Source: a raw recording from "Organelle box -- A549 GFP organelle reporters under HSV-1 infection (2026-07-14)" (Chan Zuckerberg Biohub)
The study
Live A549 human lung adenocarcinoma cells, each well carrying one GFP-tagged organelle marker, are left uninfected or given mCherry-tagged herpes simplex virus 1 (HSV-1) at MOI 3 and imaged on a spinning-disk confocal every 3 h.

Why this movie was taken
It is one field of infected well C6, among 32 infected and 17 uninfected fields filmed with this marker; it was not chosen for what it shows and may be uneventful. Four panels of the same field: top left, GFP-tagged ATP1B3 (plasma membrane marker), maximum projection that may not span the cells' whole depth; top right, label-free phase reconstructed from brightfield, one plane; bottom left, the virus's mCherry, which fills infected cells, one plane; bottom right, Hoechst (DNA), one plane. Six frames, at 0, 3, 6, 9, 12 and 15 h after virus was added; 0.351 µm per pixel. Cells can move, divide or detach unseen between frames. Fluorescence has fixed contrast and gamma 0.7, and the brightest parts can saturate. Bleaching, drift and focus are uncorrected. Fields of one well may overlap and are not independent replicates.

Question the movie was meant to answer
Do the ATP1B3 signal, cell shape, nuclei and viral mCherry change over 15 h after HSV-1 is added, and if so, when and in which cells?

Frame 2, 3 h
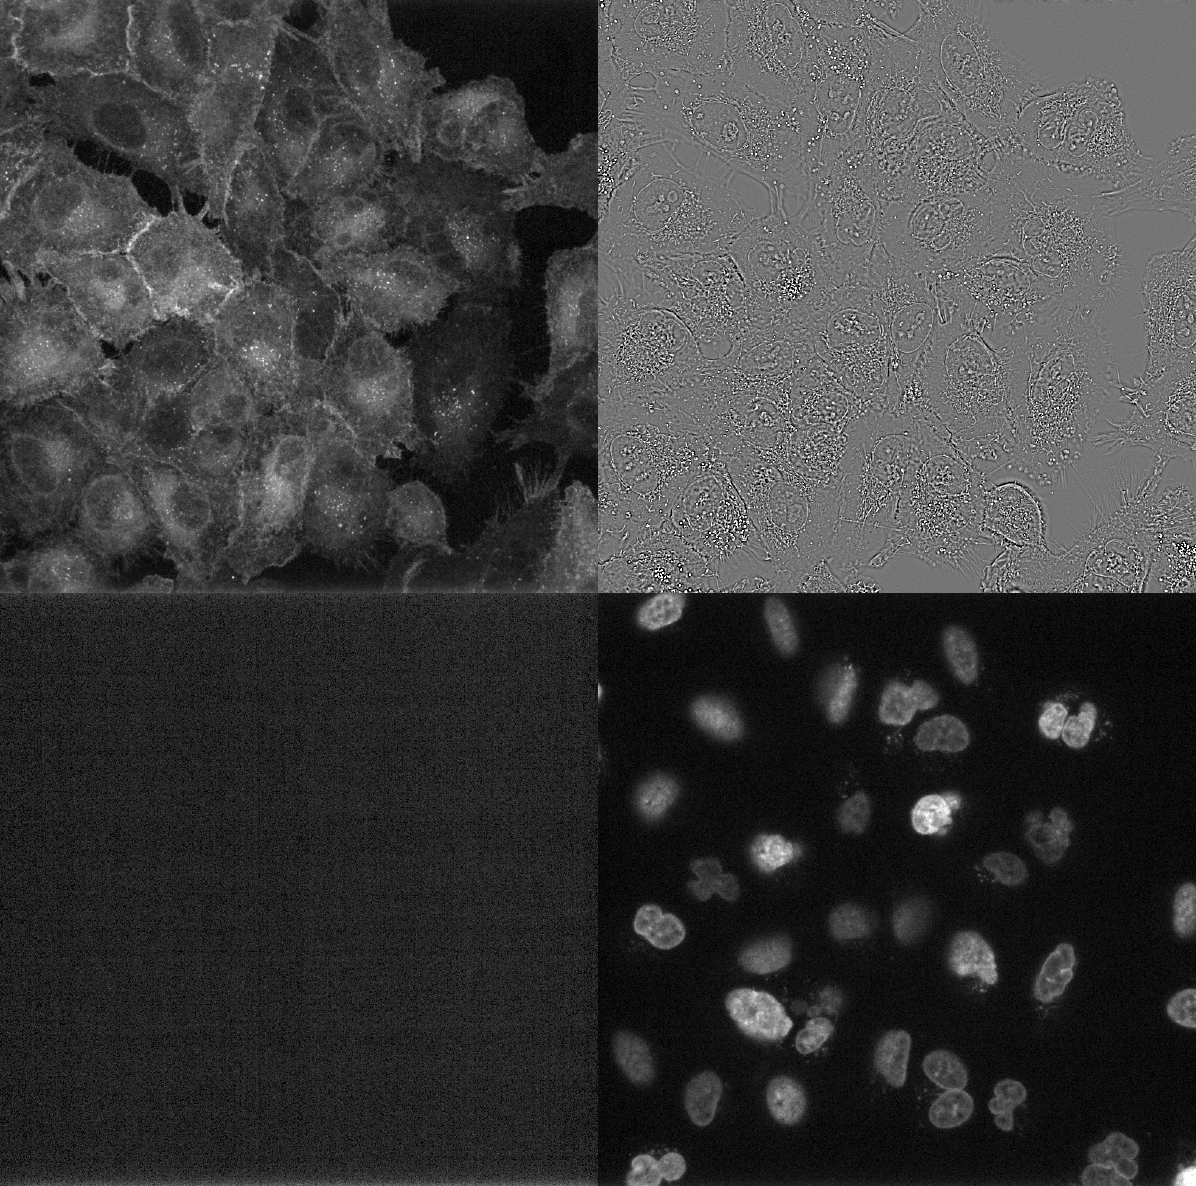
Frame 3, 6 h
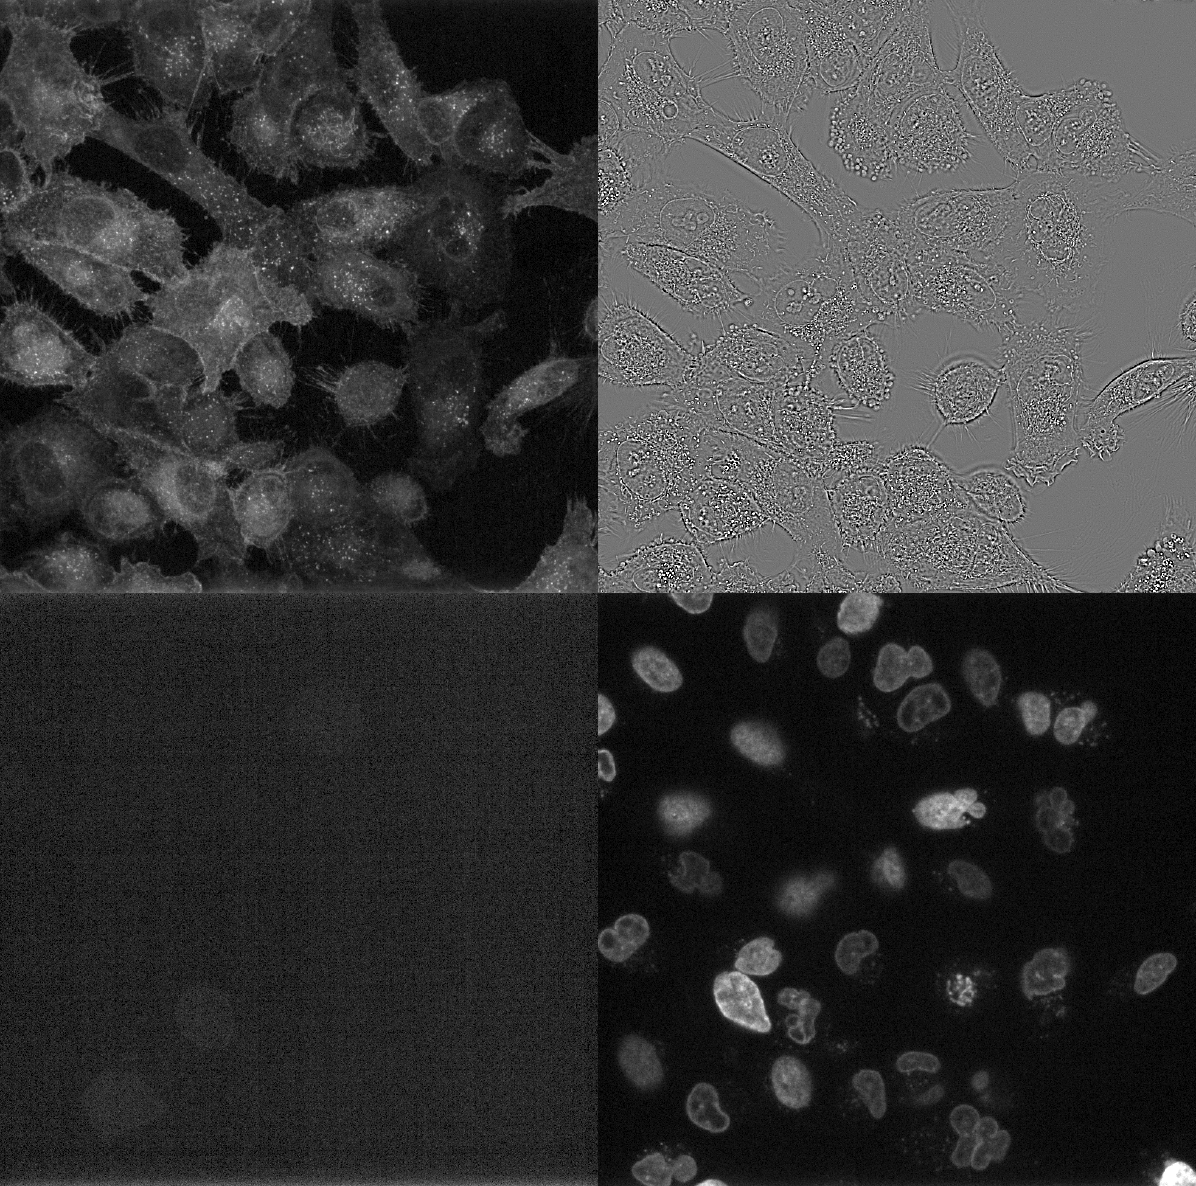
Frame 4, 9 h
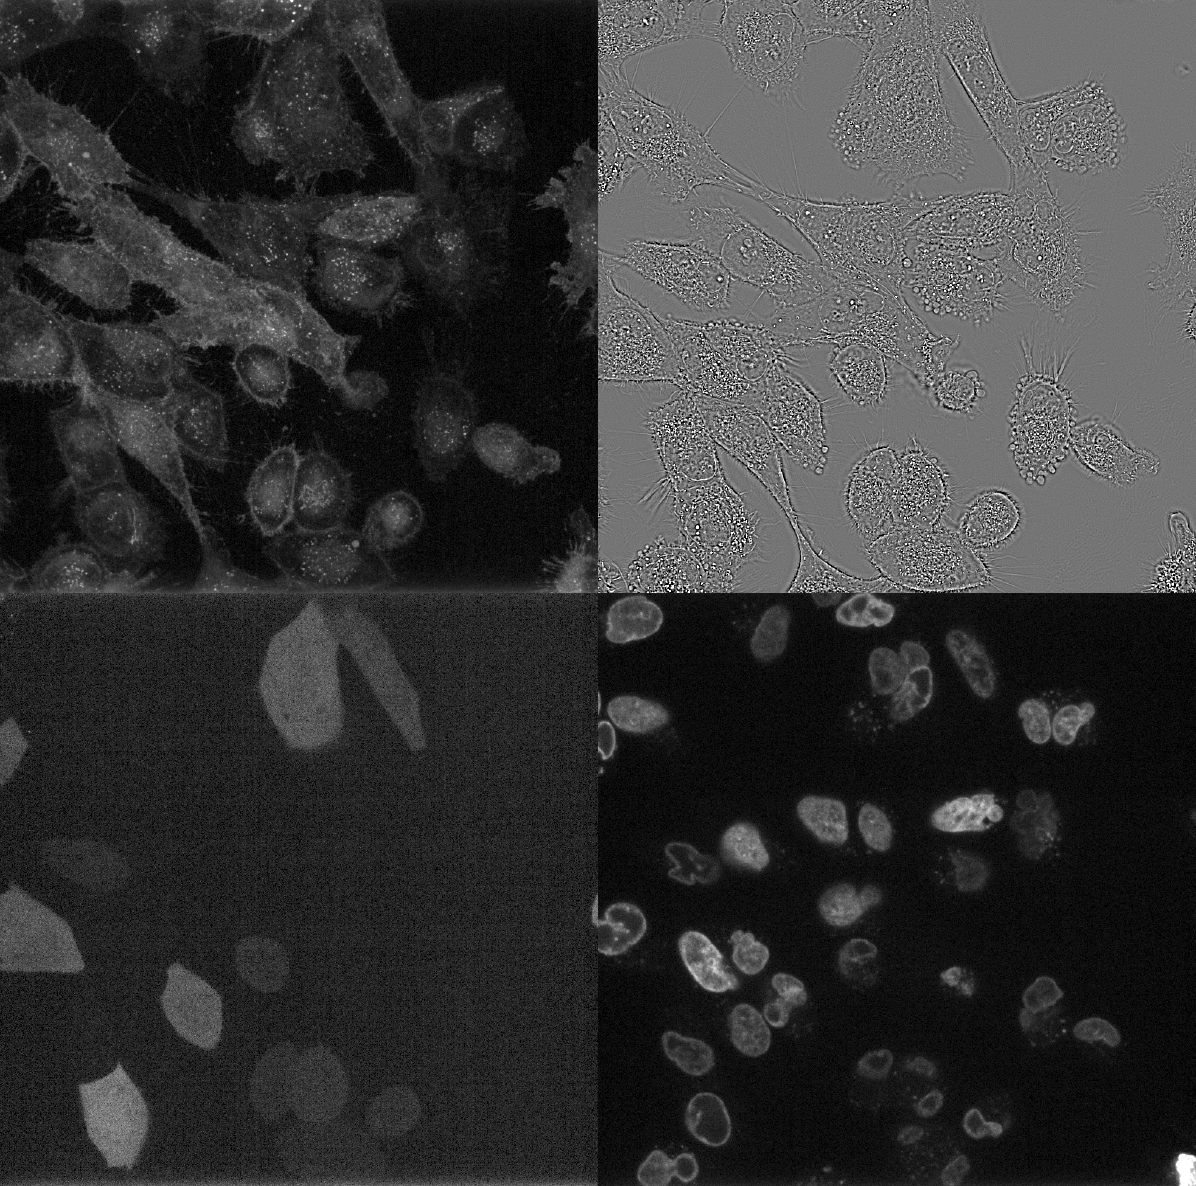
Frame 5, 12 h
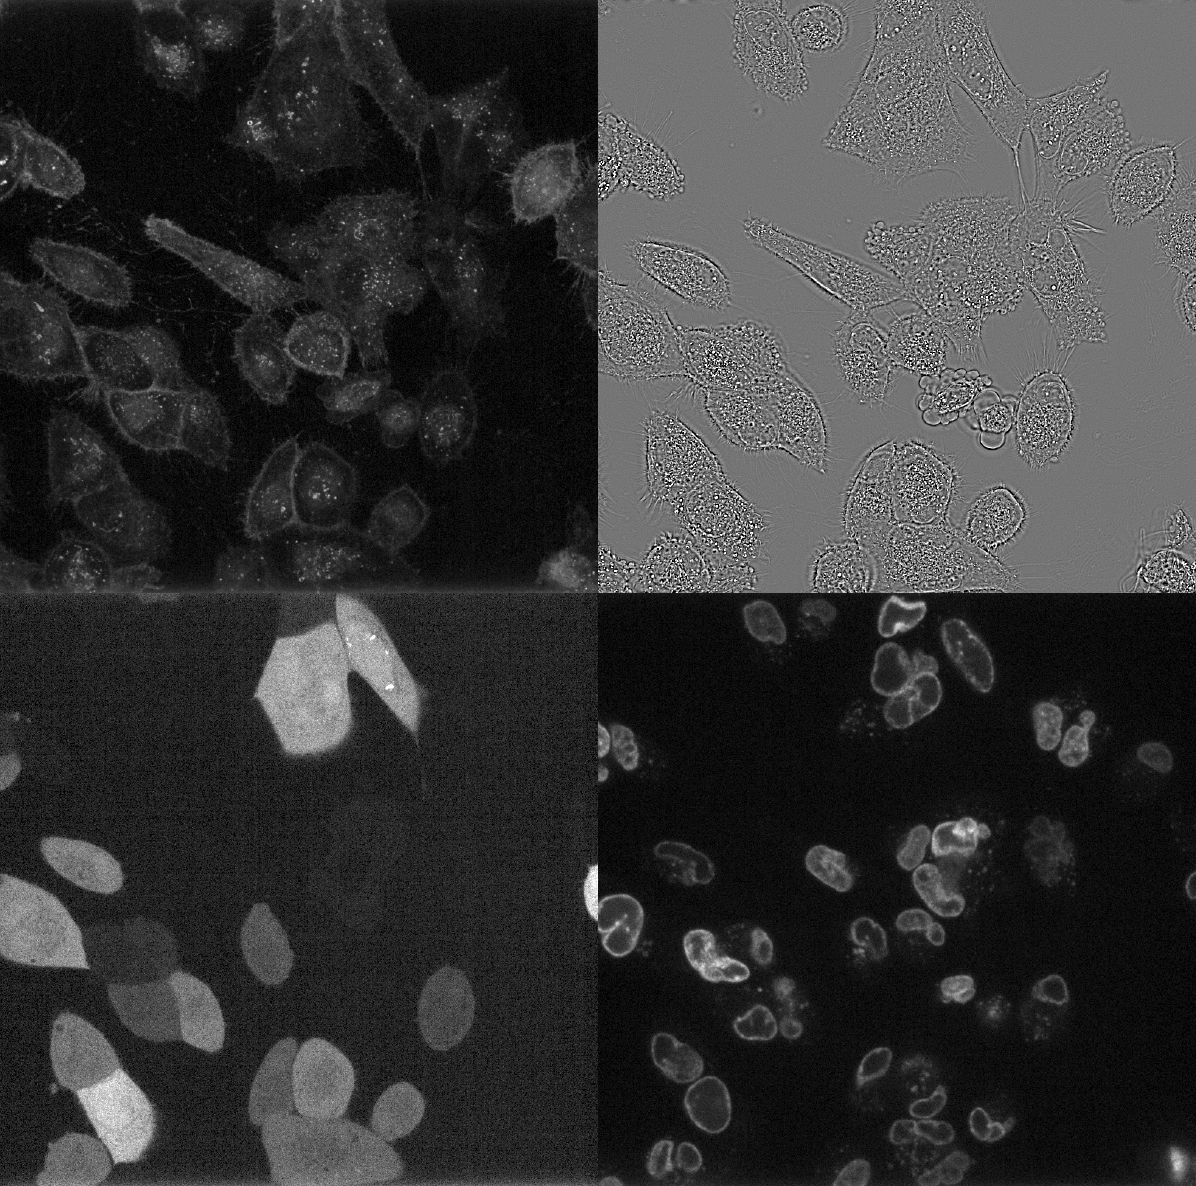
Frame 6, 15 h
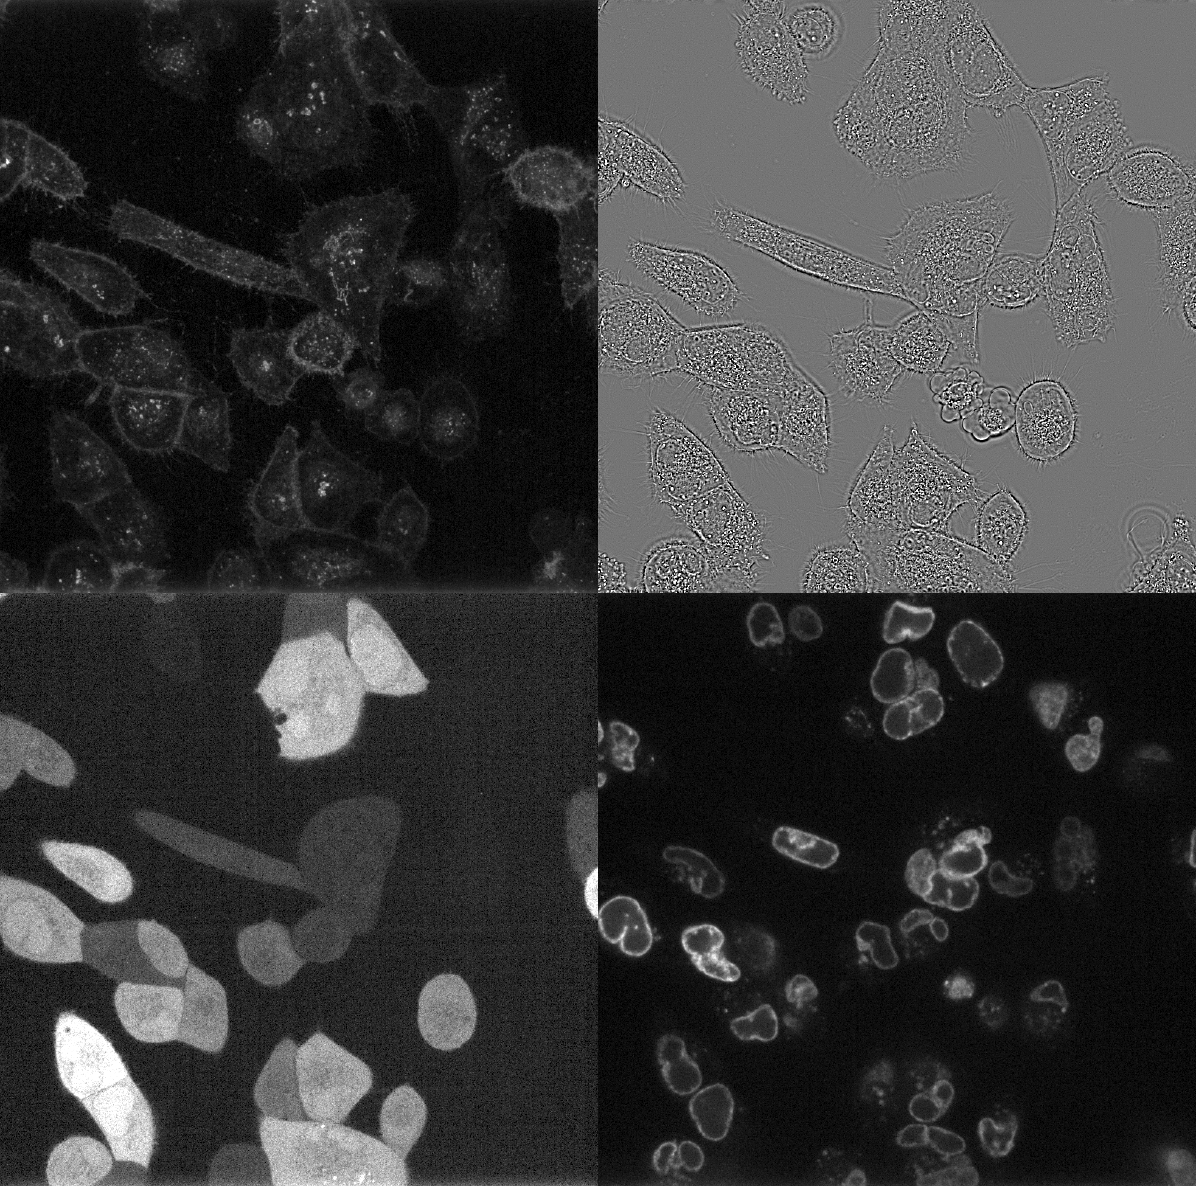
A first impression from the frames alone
Chromatin moves to the nuclear rim before the viral reporter can be seen. Seen: at 6 h about 30% of nuclei have a Hoechst rim and darker interior, while only about three cells carry faint mCherry. Nearly all rimmed, negative cells are positive by 9 h, and most rimmed, negative cells at 9 h are positive by 12 h. Uninfected nuclei almost never show rims. Established: HSV-1 replication compartments push host chromatin outward. Inference: label-free or DNA-only nuclear architecture may flag infection about one sampling interval before this reporter. The lag may only reflect a late or weak reporter and fluorophore maturation, so the order is better supported than the cause.

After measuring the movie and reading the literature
Early nuclear rims only weakly predict infection signal
In four infected fields, 12 of 19 tracked cells with DNA gathered at the nuclear edge but no viral red signal turned red within 3 hours, against 33 of 116 cells without a rim, but much of this difference tracks how sharply the nucleus is focused, and which change comes first depends on the cut-offs.

The decisive tests, a viral replication marker in the same cells, sampling finer than 3 h and Hoechst z-stacks, cannot be run here, and the tests that could be run weaken the claim that a chromatin rim appears before viral mCherry.

HSV-1 replication compartments push host chromatin to the nuclear edge (known; PMC6832731, PMC8673650). Pronounced rims are real here: in the main movie the share of nuclei with rim index >1.5 is 0, 6, 23, 49 and 66% at 3 to 15 h, against 2 of 318 uninfected nuclei in two fields.

The order is not secure. In the main movie the two strongest rims at 6 h are in cells already mCherry-positive, no negative nucleus exceeds 1.5, and at 9 h only 1 of 17 negatives is even weakly rimmed. Contrary to the reader, uninfected nuclei do show weak rims: 8 of 101 at matched times. The index follows focus (r=0.75). Matched for focus, mCherry-negative infected nuclei have no excess of weak rims (15 of 102 vs 14.3 expected at 6 h; 9 of 73 vs 11.8 at 9 h), while the same test clearly finds mCherry-positive nuclei. Which comes first flips with the cut-off: rims lead 23 to 12 at rim 1.3, lag 12 to 23 at rim 1.5, and lead 19 to 10 if bright mCherry (15) is demanded.

What remains: across four infected fields 12 of 19 tracked rimmed negatives turn positive by the next frame, against 33 of 116 unrimmed (p=0.007). With field, time and focus fixed the expectation is 8.6 (p=0.054); 6 h alone gives 7 vs 4.2 (p=0.041), 9 h alone 5 vs 4.4 (p=0.48). Leaving out the main movie or other2 removes significance. A small excess of strong rims in negatives at 6 h (5 vs 2.4 expected, p=0.031) and crops of nuclei hollowing out as they redden also favour an early rim in some cells.

Could the data handling produce it? Partly. Hoechst and mCherry are single planes, so a rim depends on where the plane cuts the nucleus, and 8-bit, fixed-contrast mCherry sets a detection floor that makes the reporter look late. Gamma was undone; projection affects only GFP, which was not used.

Best reading (about 70%): known marginalisation and reporter onset are about concurrent at 3 h resolution, with focus creating much of the lead. A true lead in a minority of cells is about 15%. In PMC6832731 an ICP4 reporter is visible before marginalisation, so any lead here would be over this mCherry, not over viral gene expression. Cause is inferred throughout.

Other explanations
1) Focus or optical sectioning as sole source of rims in mCherry-negative cells, about 25%: for, rim vs focus r=0.75 in uninfected nuclei and no excess of weak rims after matching; against, 5 strong rims vs 2.4 expected at 6 h, 3 of 13 vs 0 of 79 in one focus bin, residual AUC 0.63, and some rimmed negatives hollow out as they turn red.
2) A true lead over this reporter in a minority of cells, about 15%: for, 5 of 6 tracked negatives with rim >1.5 convert, and rims lead 34 vs 5 when a bright mCherry cut-off (15) is required; against, the latter lead grows simply by raising the reporter cut-off, order reverses at rim 1.5/mCherry 2, and stratified p=0.054. 
3) Sharply focused or dim nuclei belong to cells about to turn positive, so rim is a proxy: sharpness AUC 0.71, dimness 0.64. Not separable; overlaps with 1.
4) Link errors: unlikely as the cause; unambiguous links give the same result (10/16 vs 28/99).
(Percentages are for the explanations of the association in negative cells, not exclusive of 3 and 4.)

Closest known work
PMC6832731 (opened; nearest): live Hoechst imaging of EYFP-ICP4 HSV-1, MOI 5, Vero, every 10 min. ICP4 foci at 2 hpi, large compartment about 4 hpi with host chromatin relocating to the periphery; in B cells enlarged compartments after 7.5 hpi; compartment growth and marginalisation concurrent. Same: Hoechst rim within hours. Differs: an immediate-early reporter that precedes marginalisation, other cells. Left as new: only the frame-by-frame order against a cell-filling mCherry in A549, which is not established here.
PMC8673650 (opened): spinning-disk Hoechst and VP26-mCherry at 4, 8, 12 hpi; chromatin shifted to the border, only slightly further from 8 to 12 hpi. No single-cell order.
PMC13506004 (opened): nuclear DNA blebs and cytoplasmic DNA at 1 hpi, independent of viral gene expression. A DNA-stain change that does not need viral gene expression; not a rim.
PMC5671993 (abstract only): onset of HSV-1 gene expression varies by over 3 h among cells.
PMC5473834, PMC5378911 (abstracts only): marginalisation in HSV-1 infection.
PMC11180103 (abstract only): label-free deep learning detection of cytopathic effect, including HSV.

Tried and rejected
Rim counts alone: rejected, focus-dependent. Edge sharpness divided by mean: rejected as a focus control because rims raise it; outer-edge slope over rim peak used instead, which rims may also raise, so matching may over-correct. Cut-offs rim 1.2-1.5 and mCherry 1.5, 2, 3 tried: pooled association kept, but several single-time tests are not significant (9 h at rim 1.2 was, p=0.022). Strict negatives (<1.3): AUC 0.75 raw, 0.64 corrected. Leave-one-movie-out and unambiguous-link tests run. About a third of 6 h negatives (29 of 102) were not linked and are missing from the conversion rates. No p value is corrected for the several cut-offs tried. An unfound nucleus-based deep-learning paper remained only a recollection and is not used.

